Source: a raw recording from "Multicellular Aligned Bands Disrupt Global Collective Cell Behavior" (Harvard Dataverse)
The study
The authors confine primary pig aortic valve interstitial cells to microcontact-printed circular collagen islands, nominally 400 µm across, on polyacrylamide gels of about 20 kPa, and study their collective organisation and behaviour. Other experiments image islands daily, untreated or with calcium depleted by EDTA.

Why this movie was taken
It is one of a set of untreated time-lapses following single islands; it was not chosen for what it shows and may be uneventful. Cell type is inferred from the paper. Grey is phase contrast; red is the authors' overlay, inferred to be propidium iodide (dead-cell nuclei), reportedly applied at the start. Red brightness is uncalibrated and changes across the whole experiment, so fading does not show recovery or clearance. There are 50 frames, inferred 30 min apart (about 24.5 h), at about 1 µm per pixel (inferred); no clock or scale bar. Culture age at the start is unknown; no stimulus is recorded. The crop follows the island; any black margins lie outside the camera field. Grey was divided by each frame's median; abrupt whole-frame focus or shading changes are artefacts.

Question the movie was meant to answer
How do the arrangement, shape and movement of cells in a confined island change, if at all, over about a day, and where are the red-marked nuclei?

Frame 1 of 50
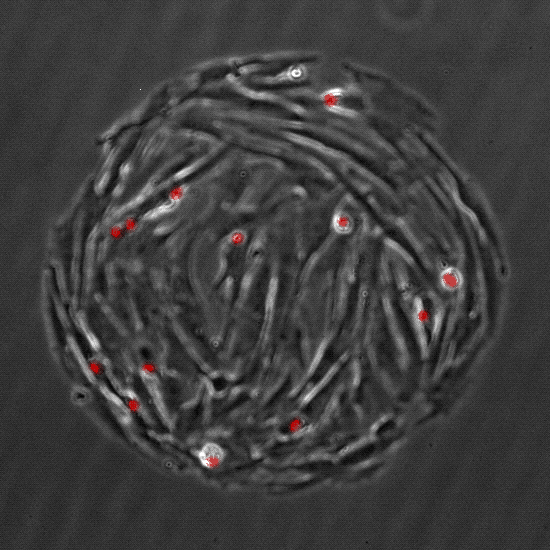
Valve interstitial cells are the fibroblast-like cells that maintain the aortic valve's collagen matrix. When activated they become contractile, pulling on the matrix through actomyosin and focal adhesions and on each other through cadherin junctions, which need calcium. Here the printed collagen limits where they can adhere, so the group balances its contraction against the soft gel inside a fixed circular boundary. The movie asks whether that balance holds, or whether cells reorient, migrate, pull apart or die over a day without added treatment.

The island starts as a crowded, nearly continuous sheet of spindle-shaped cells that already has order. Cells at the rim lie along the boundary in curved bundles, probably because an elongated cell at an adhesive edge can spread only along it. Interior cells run obliquely or across the island in local, differently oriented streams. In the lower interior, thin cell processes ring a small spot much darker than the bare gel outside, so it is more likely dense cell material or an out-of-focus edge than an open gap.

About 13 propidium iodide-marked nuclei, indicating lost membrane integrity, are scattered through rim and interior; two lie within half the radius of the centre, about what an even scatter would give. A few coincide with rounded, phase-bright bodies, consistent with dying, detaching cells; others overlie elongated cells, so which cell owns the nucleus is uncertain. One frame cannot show motion or when these cells died.

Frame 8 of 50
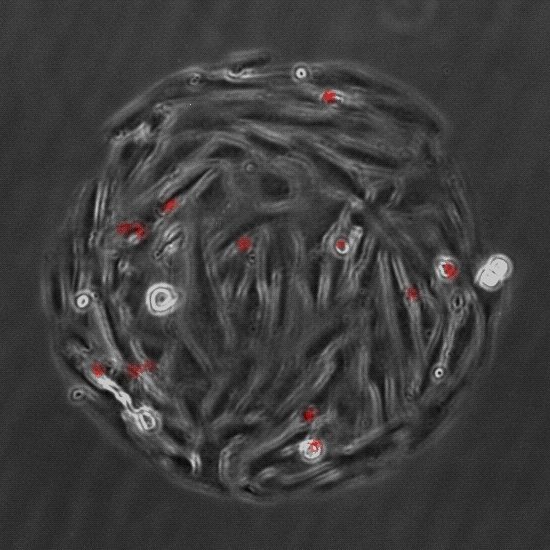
The sheet stays confined while its living cells divide and rearrange. In the upper-left interior, an elongated cell rounds up, becomes a bright pair, then flattens to dim, spread shapes over about an hour. That sequence fits mitosis, in which cells loosen their adhesions, stiffen their cortex, divide and respread. Other pairs appear at several sites, including one now bulging from the right rim; a single rounded cell in the left interior is probably entering division. The beaded, phase-bright cell at the lower-left rim could be dividing or retracting.

Neighbours have closed the break in the upper rim, so cells there spread into free space rather than being pulled apart. In the lower interior, a small curled cell shows briefly and then flattens into the sheet.

The same 13 or so propidium iodide-marked nuclei remain. One at the lower rim travels steadily counterclockwise along the edge, roughly 90 µm in 3.5 h, probably carried by crawling cells. One at the lower left instead moves about 30 µm clockwise in the first two hours, and most others barely move, so the island is not rotating as one. Contrary to my earlier suggestion, the rounded marked bodies have stayed attached.

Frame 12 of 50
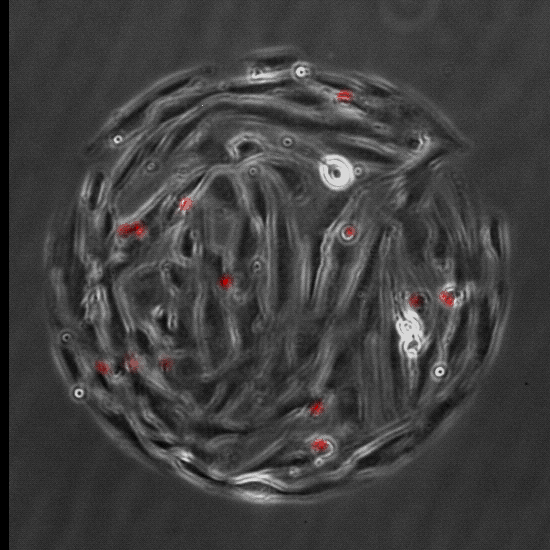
The sheet keeps renewing itself by division without losing its layout. The rounded cell in the left interior became a bright pair by the next frame, then flattened, which supports my mitosis reading. Another cell at the left rim rounded, paired and respread within about an hour and a half, and the pair bulging from the right rim settled back along the edge. By now a new rounded cell and a bright pair have appeared in the right half. None clearly owns a propidium iodide-marked nucleus.

The upper-rim bundle has extended along the boundary at both ends, while cells beneath it stay in an arch above steeper interior streams. Rim spreading probably guides this, perhaps with tension where strands converge at the right shoulder.

The 13 marked nuclei remain. The central one stays put, then shifts about 35–40 µm in one interval, probably dragged by neighbours or loosely attached; those near the lower rim barely move, so the earlier travel was not sustained.

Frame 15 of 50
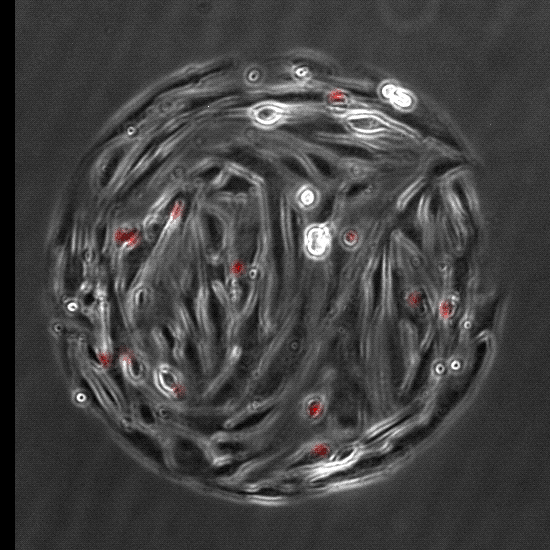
Division is still adding cells within the sheet, and their shape changes remain brief and local. The bright pair in the right half flattens among elongated neighbours by the next frame. At the upper-right rim, a cell rounds up and becomes a pair within 30 minutes, a clear mitotic sequence. The round cell in the upper interior is less certain: it next appears with a beaded trailing process, as does another cell nearby, and both sets of beads are gone by the following frame. Respreading after division or brief retraction would fit either. Just below them, a twisted bright cell has now rounded into a large lobed body beside a smaller round one, probably in mitosis. In the upper-left interior, a spindle beside a marked nucleus swells into a lens, shows two bright bulges, then flattens within an hour, which also fits division. Two thickened spindles in the upper arch may now be starting to round while still anchored at both ends.

The upper-left rim break has narrowed as cells spread along it, whereas the edge just below the right shoulder has drawn inward, perhaps because contraction locally exceeds adhesion. The arch persists above steep interior streams.

The same 13 propidium iodide-marked nuclei remain. One in the lower-left interior shifts inward and downward by roughly 20 µm, probably carried by neighbours; bright cells nearby do not clearly own these nuclei, so this activity is not evidence of new death.

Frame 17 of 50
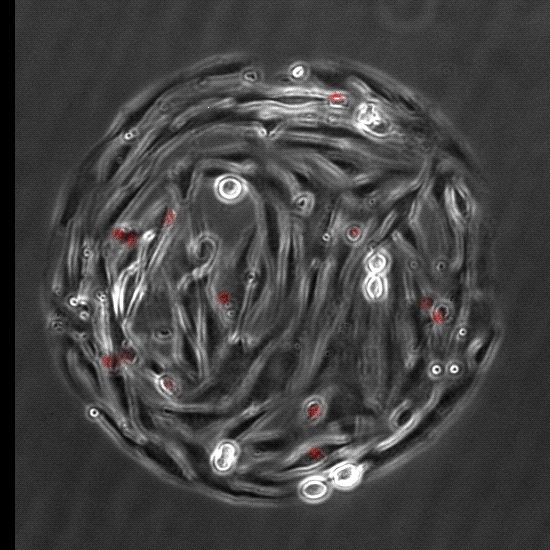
Several cells are rounding or dividing close together in time, giving the clearest burst of division so far. Both thickened spindles in the upper arch did round. One becomes an irregular bright mass and is flat again 30 minutes later; the other rounds, then turns lobed, which fits cytokinesis or cortical blebbing as it respreads. In the right half, a spindle becomes a pair stacked along its former long axis, so the daughters stay aligned with their stream. This fits the common rule that elongated cells divide lengthwise, and it helps explain why division does not erase the layout. Newly rounded cells appear along the lower rim and in the upper-left interior, where a neighbour curls into a hook, perhaps retracting as local tension drops.

All 13 propidium iodide-marked nuclei remain. The central one moves about 30 µm toward the lower interior, mostly in the first half hour, probably carried by neighbours. In the lower-left interior, a bright pair forms beside a marked nucleus and then flattens, so that nucleus probably belongs to a separate dead cell.

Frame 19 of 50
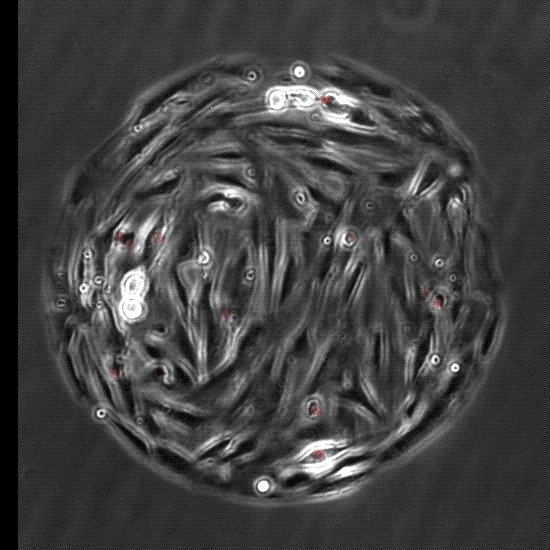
The burst of division is resolving as cells respread, and daughters mostly rejoin their local stream. At the upper arch, the lobed cell opens into two elongated, side-by-side cells, which favours cytokinesis over blebbing. Beside it, a spindle thickens, then becomes a pair lined up along the arch. In the left interior, a bright strand bends into an S, then becomes a pair near its former axis. The right-half pair had flattened within 30 minutes. At the lower rim, one rounded cell flattens along the edge and the other becomes a lobed pair across it; by now a compact, very bright ball lies near where that pair was, possibly a daughter that has not respread, a dying cell or a fragment. The upper-left hook tightened, then gave way to spread cells, so any retraction was brief.

Twelve propidium iodide-marked nuclei are clear. The thirteenth, lower-left, faded as its rounded body darkened and a hook-shaped cell appeared around it; dimming overlay prevents calling this clearance. Marked nuclei at the top, left and right shifted roughly 10–20 µm, mostly counterclockwise, but others stayed put or moved differently, so neighbours probably carry them locally rather than the island rotating.

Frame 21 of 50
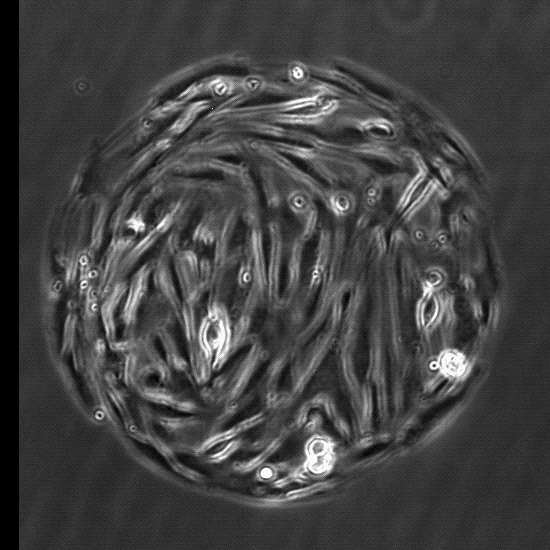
Living cells are still dividing, and one at the lower rim shows that a dead nucleus can lie against a dividing cell. A spindle overlapping a propidium iodide-marked nucleus rounds within 30 minutes, then becomes a pair. Division argues that the dead nucleus belongs to another cell above or below it. The daughters lie across the rim although the mother lay along it, so lengthwise division is not universal here.

The earlier pairs in the left interior and upper arch flatten into elongated cells along their streams. A spindle in the lower-left interior has thickened, perhaps entering mitosis, while the rounded, mottled cell at the lower-right rim could be dividing or dying. The curled upper-interior cell becomes a horseshoe, then a fainter ragged patch; retraction or respreading would fit.

The marker dims everywhere and is no longer visible, yet the formerly marked round body right of centre persists. It travels roughly 30 µm toward the arch, probably carried by neighbours, so signal loss is not clearance.

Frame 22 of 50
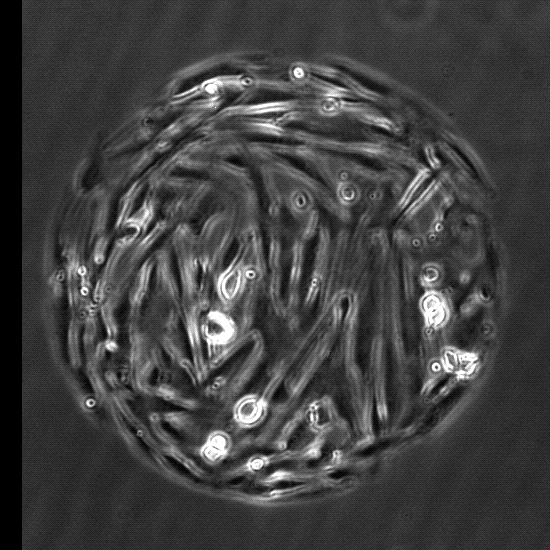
A second cluster of divisions is under way, and one rounding cell shows how cells can divide without losing their place. The thickened spindle in the left interior has rounded within 30 minutes, supporting mitotic entry. Fine parallel strands still run from its lower side toward its former footprint, probably retraction fibres left on adhesions. In other cells, such fibres help orient the spindle and guide respreading. A neighbour just above is thickening, and another cell toward the lower rim has rounded while keeping one process.

Two spindles became pairs in the same half hour. The right-side pair is stacked along its mother's axis, whereas the lower-left pair is tilted steeply from its mother's, so alignment is a tendency only. The earlier lower-rim pair has already flattened. The mottled lower-right cell is now irregular and lobed; respreading after division or blebbing would fit. The arch and steep streams persist, and no propidium iodide signal is visible to report on death.

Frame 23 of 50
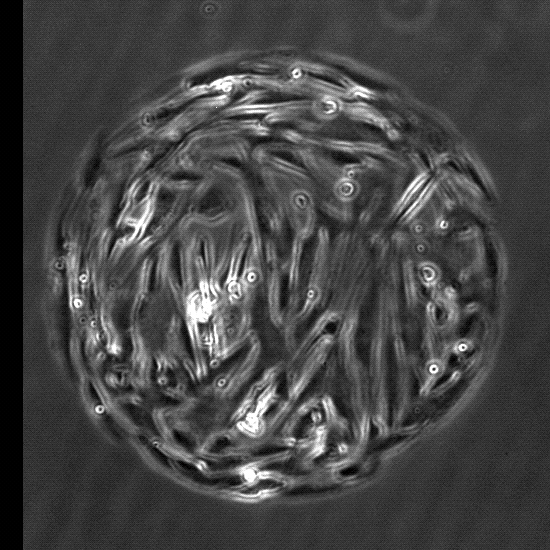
The second cluster of divisions is ending quickly as cells pull themselves flat again, mostly along tracks they already occupied. The rounded cell in the left interior becomes a ragged bright mass drawn out along its stream, with strands above and below, which fits respreading along its retraction fibres. The cell nearer the lower rim does much the same, opening into a lobed body with broad, ragged extensions along its retained process. Neither shows a clear pair, so cytokinesis may have fallen between frames, or they may have respread without dividing.

Both earlier pairs flatten, the right-hand one into a dim, irregular patch. The mottled lower-right cell has lost its bright lobes, favouring respreading over death, although a small round body nearby could be a shed fragment. The thickened neighbour in the left interior has thinned, so I cannot confirm mitotic entry there.

The arch and steep streams persist; small gaps between cells show only local shuffling.

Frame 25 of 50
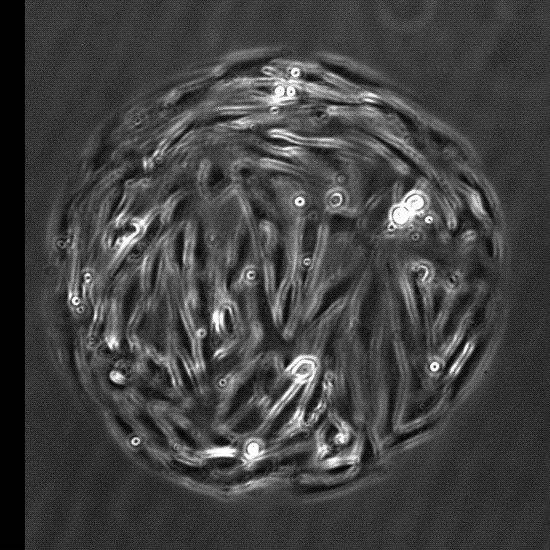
Division resumes at the right shoulder, where a diagonal spindle that bridged the arch and the steep interior streams thickens into a lens and, half an hour later, has become two bright, touching round cells. They lie along their mother's long axis, which fits lengthwise mitosis; most of the small bodies around them were already nearby, so they are weak evidence for fragmentation.

The cells from the previous burst keep respreading. The left-interior mass thins into strands and then a dim hook, and the cell near the lower rim flattens within 30 minutes. A spindle beside it draws its upper end back roughly 40 µm, leaving a blunt, bright, hooked tip. That suggests released adhesions and retraction, or early rounding for division.

Small round bodies seem to slide clockwise along the upper rim but counterclockwise along the lower-left rim, so traffic at the boundary is local rather than a shared rotation. The lower edge has drawn slightly inward, perhaps through contraction, while the arch and streams persist.

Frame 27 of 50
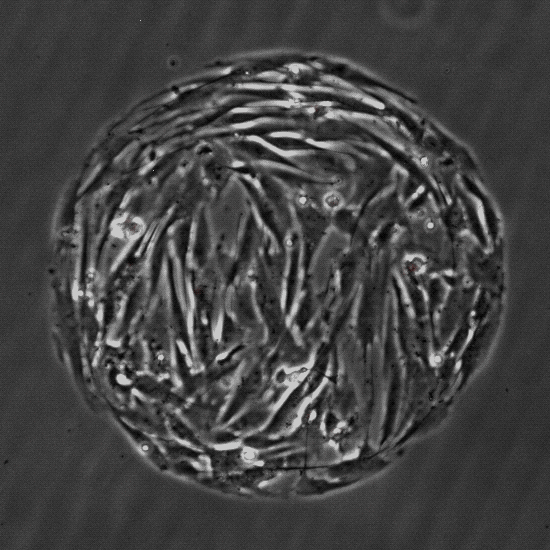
The right-shoulder division resolves within an hour, and its products separate along the mother's axis. One of the two round cells flattens first, drawing out into a ragged strip while its partner stays bright. Half an hour later both have spread, leaving a dark, bright-edged body and a short bright strand farther up the same diagonal. This supports completed mitosis. The hooked cell near the lower rim rounds at its upper end, then flattens and extends sideways. No clear pair forms, so reversible retraction or a division between frames remains possible.

Propidium iodide is faintly visible again over ragged round bodies at left and right and a spot in the arch. It returns as focus sharpens, so defocus probably contributed to the earlier loss I described as dimming. These faint signals are not evidence of new death.

Smooth patches among interior cells look like the bare gel outside, suggesting small gaps or very thin cells; their opening time is unclear. The arch and steep streams persist.

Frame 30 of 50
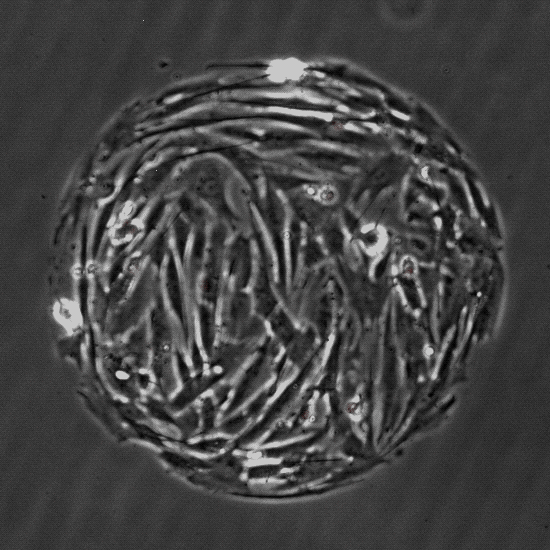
Living cells enter another round of rounding, this time at both the rim and the interior. A spindle in the lower arch rounds within half an hour and is flat by the next frame, too fast to show whether it divided. At the upper rim, a cell curls into a bright loop and then a compact, irregular mass, while a thin straight process remains along the boundary. Now a left-rim cell bulges outward, and one right of centre has rounded but keeps a tail. Mitosis fits all three, but none yet shows a clear pair.

The ragged lower-interior cell draws out into spindles parallel to its neighbours, sharpening that diagonal stream, while the arch persists. The lower-left and lower-right edges become notched, probably because cells there shorten or lose adhesion.

Faint propidium iodide marks several sites, including a ragged body in the lower right. It may be one of the original dead nuclei, so new death is not shown.

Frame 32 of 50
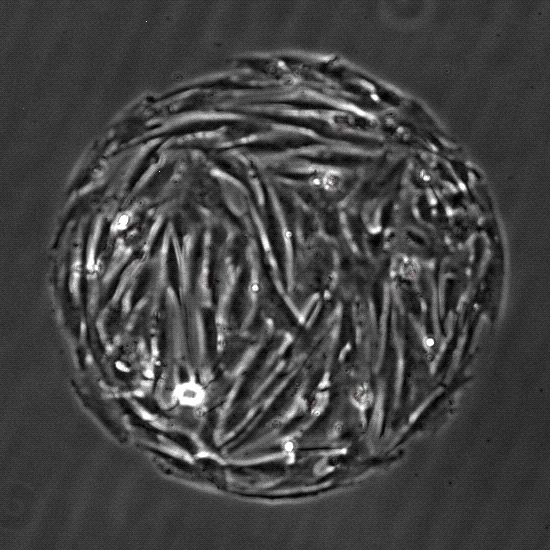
The rounded cells respread rapidly as another enters the cycle. The upper-rim and left-rim cells both flatten along the boundary within half an hour. The left one leaves elongated strips inside the circle, so its bulge was a brief rounding, not escape from the collagen. The cell right of centre breaks into a forked, lobed mass, then dims to a short hook. Fast respreading favours completed mitosis over death, but no clean pair appears, so division is unproven.

In the lower-left interior, a dark-bodied spindle shortens and thickens, its edges brightening, then rounds into a bright ring. Fine strands still extend up and right along its former axis, probably retraction fibres that could guide respreading. This strongly suggests mitotic entry.

The left rim is smoother because its bulge has flattened, while the lower-left notch persists, so respreading has not yet undone the retraction there. Faint propidium iodide stays with the same ragged bodies; two in the lower right and one right of centre shift about 12–14 µm, mainly toward the arch, and none marks the newly rounded cell. The arch and streams persist.

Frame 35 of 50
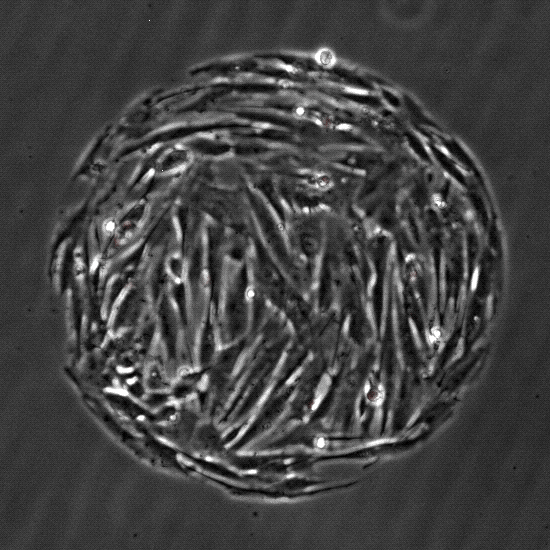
A complete division now plays out in the left interior. A steep spindle thickens into a lens, with fine strands trailing below it, then becomes two touching round cells stacked along its axis half an hour later. By the next frame both have flattened, leaving only a small loop and narrow strips in the same stream. The persistent lower strands are probably retraction fibres that preserve the mother's footprint, helping division leave the stream intact.

The rounded lower-left cell respreads within 30 minutes into an oblique bright mass that reaches the strand on its right, then breaks into roughly parallel, bright-edged strips. That supports guided respreading and probably two daughters, although no clear pair was caught.

A round cell has just appeared on the upper rim; it could be entering mitosis, detaching, or settling from the medium. Right-shoulder cells look more aligned with the boundary. Faint propidium iodide remains on familiar ragged bodies, with only small shifts, and marks neither dividing cell.

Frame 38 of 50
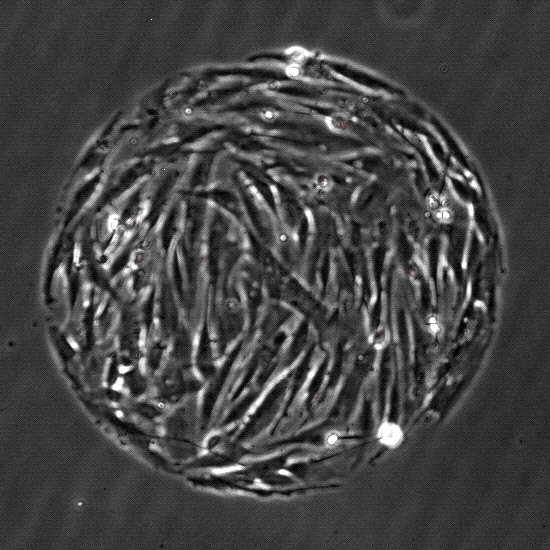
Cells keep rounding and respreading inside a layout that holds. The narrow strips left by the left-interior division lengthen side by side in their stream, supporting lengthwise daughters. Near the centre, a cell beneath the arch folds into a bright ring, then opens within an hour into curved strips. Division fits, but no pair appears. At the lower-right rim, a large, very bright round cell appears in the last half hour; it could be mitotic, detaching or newly settled.

The round cell on the upper rim slides about two diameters counterclockwise in 30 minutes, then stalls and becomes a lobed mass. Moving while round suggests loose attachment, making ordinary mitosis less likely, though its lobes could be blebbing or respreading. The lower-left rim bundle instead advances clockwise along the boundary, so edge traffic remains local.

A propidium iodide-marked body in the lower right travels about a seventh of the island's diameter toward the arch along its steep stream, probably carried by living cells. New death is not shown.

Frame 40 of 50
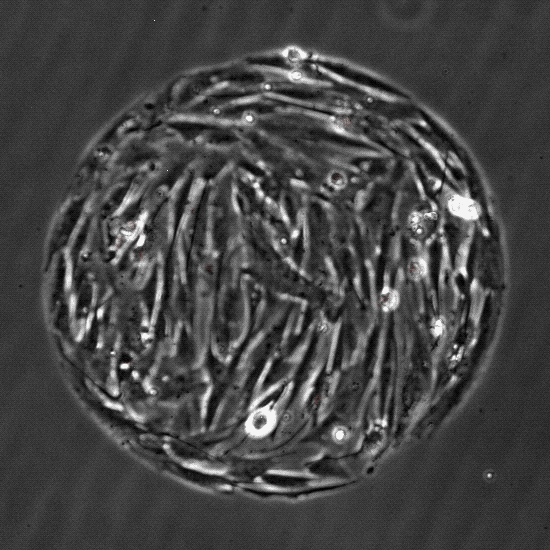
Division is still under way, caught at three stages in the same hour. The bright round cell at the lower-right rim becomes two touching lobes in 30 minutes, then a darker, spread body edged with bright beads. That favours mitosis over the detachment or settling I left open, though the beads could be blebs. At the right rim, a cell rounds into a bright ring and then lengthens into a two-lobed body, fitting cytokinesis. In the lower interior, a ring-shaped cell replaces part of a bright spindle bundle and keeps a tail along its stream, so it is probably entering mitosis.

The upper-rim body behaves differently: it stays rounded and nearly stationary, which further weakens mitosis and suggests a poorly attached or dying cell.

The propidium iodide-marked body right of centre keeps moving toward the arch, roughly 30 µm in steady steps, while most other marked bodies shift little. Its steep stream therefore probably carries it locally. Arch and streams persist.

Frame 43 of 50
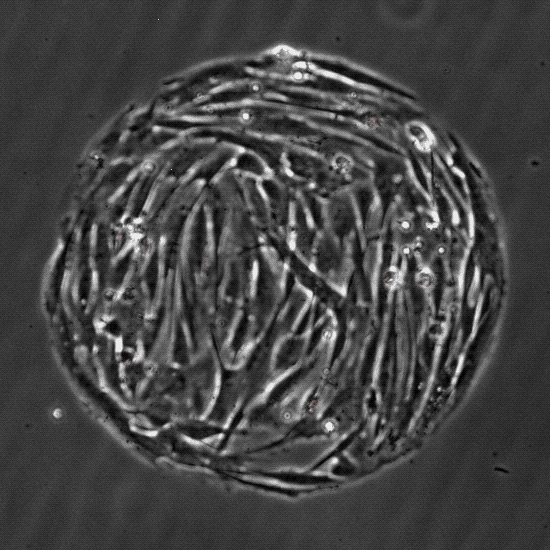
The lower-interior cell completes its division. The ring I read as mitotic entry becomes two touching round cells within 30 minutes, lined up roughly with the stream, then a ragged mass and by now strips running along it. The right-rim pair also flattens among boundary cells, and another cell rounds at the right shoulder, then becomes an oval ring, probably mitotic.

The upper-rim body now flattens into a low, tapered cap, so my suggestion that it was dying looks wrong; it is more likely a living cell regaining adhesion.

Two propidium iodide-marked bodies right of centre move in opposite directions, one toward the arch and its neighbour away from it, probably carried by adjacent cells sliding past each other. Beside them, an unmarked clump disperses into beads, perhaps fragments of a dead cell.

Near the centre, a broad, dark diagonal patch narrows into a sharp-edged strap across the streams, probably a cell contracting between its anchors. Arch and streams persist.

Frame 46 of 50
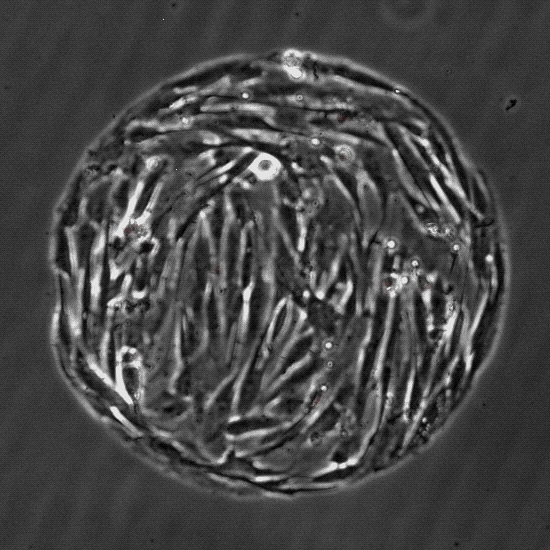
A cell under the arch's apex enters what is probably mitosis, while most of the island keeps its layout. It appears in the last half hour as a large, bright ring where a bright-edged strand lay before. Spindles and thin strands still run from it down and to the left, possibly including its own retraction fibres, and no propidium iodide marks it. The right-shoulder ring had flattened within 30 minutes into strips along the boundary, which fits division, though no pair was caught.

The strap-like cell near the centre now looks more like a migrating or retracting cell than one contracting between fixed anchors: its upper part thins to a tail as its lower end broadens into a dark patch.

The upper-rim body pulls up from its cap into a rounded, granular form against a bright neighbour, so my reading that it was regaining adhesion does not hold; weak attachment or injury is possible again.

The left rim draws slightly inward and notches, probably through local contraction. Most faintly marked bodies barely shift, but one in the arch slides about 27 µm counterclockwise along the strands in 1.5 h, probably carried by living cells. New death is not shown.

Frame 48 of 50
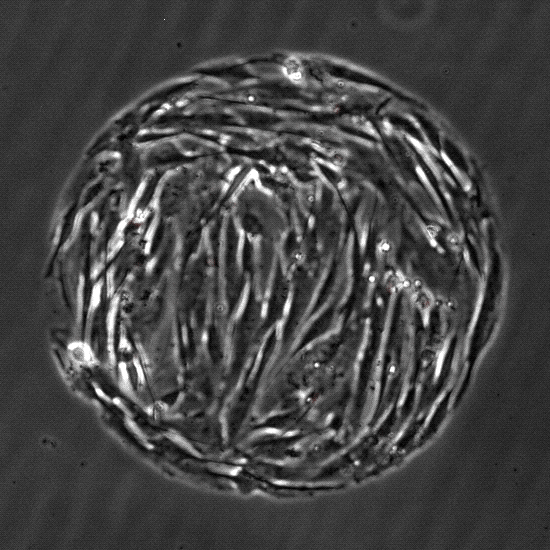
The cell under the arch's apex completes what looks like a division, confirming the mitotic entry I proposed. Its ring becomes two touching bright lobes within 30 minutes, then flattens into a bent bright strand. One arm of that strand follows the spindles toward the lower left, so respreading may be using the old footprint. A dark body has appeared just below and could be a daughter, but I cannot trace it.

At the lower-left rim, a cell first curls into a bright loop, then rounds up beside frayed edge strands. Mitotic entry or retraction after losing adhesion would both fit.

The central strap-like cell pulls in its long tail by the next frame and is no longer distinguishable, with oblique, nearly parallel spindles now running through its place. That favours retraction and realignment over a fixed contractile strap.

The upper-rim body persists. One faintly propidium iodide-marked body right of centre slides about 14 µm away from the arch; new death is not shown.

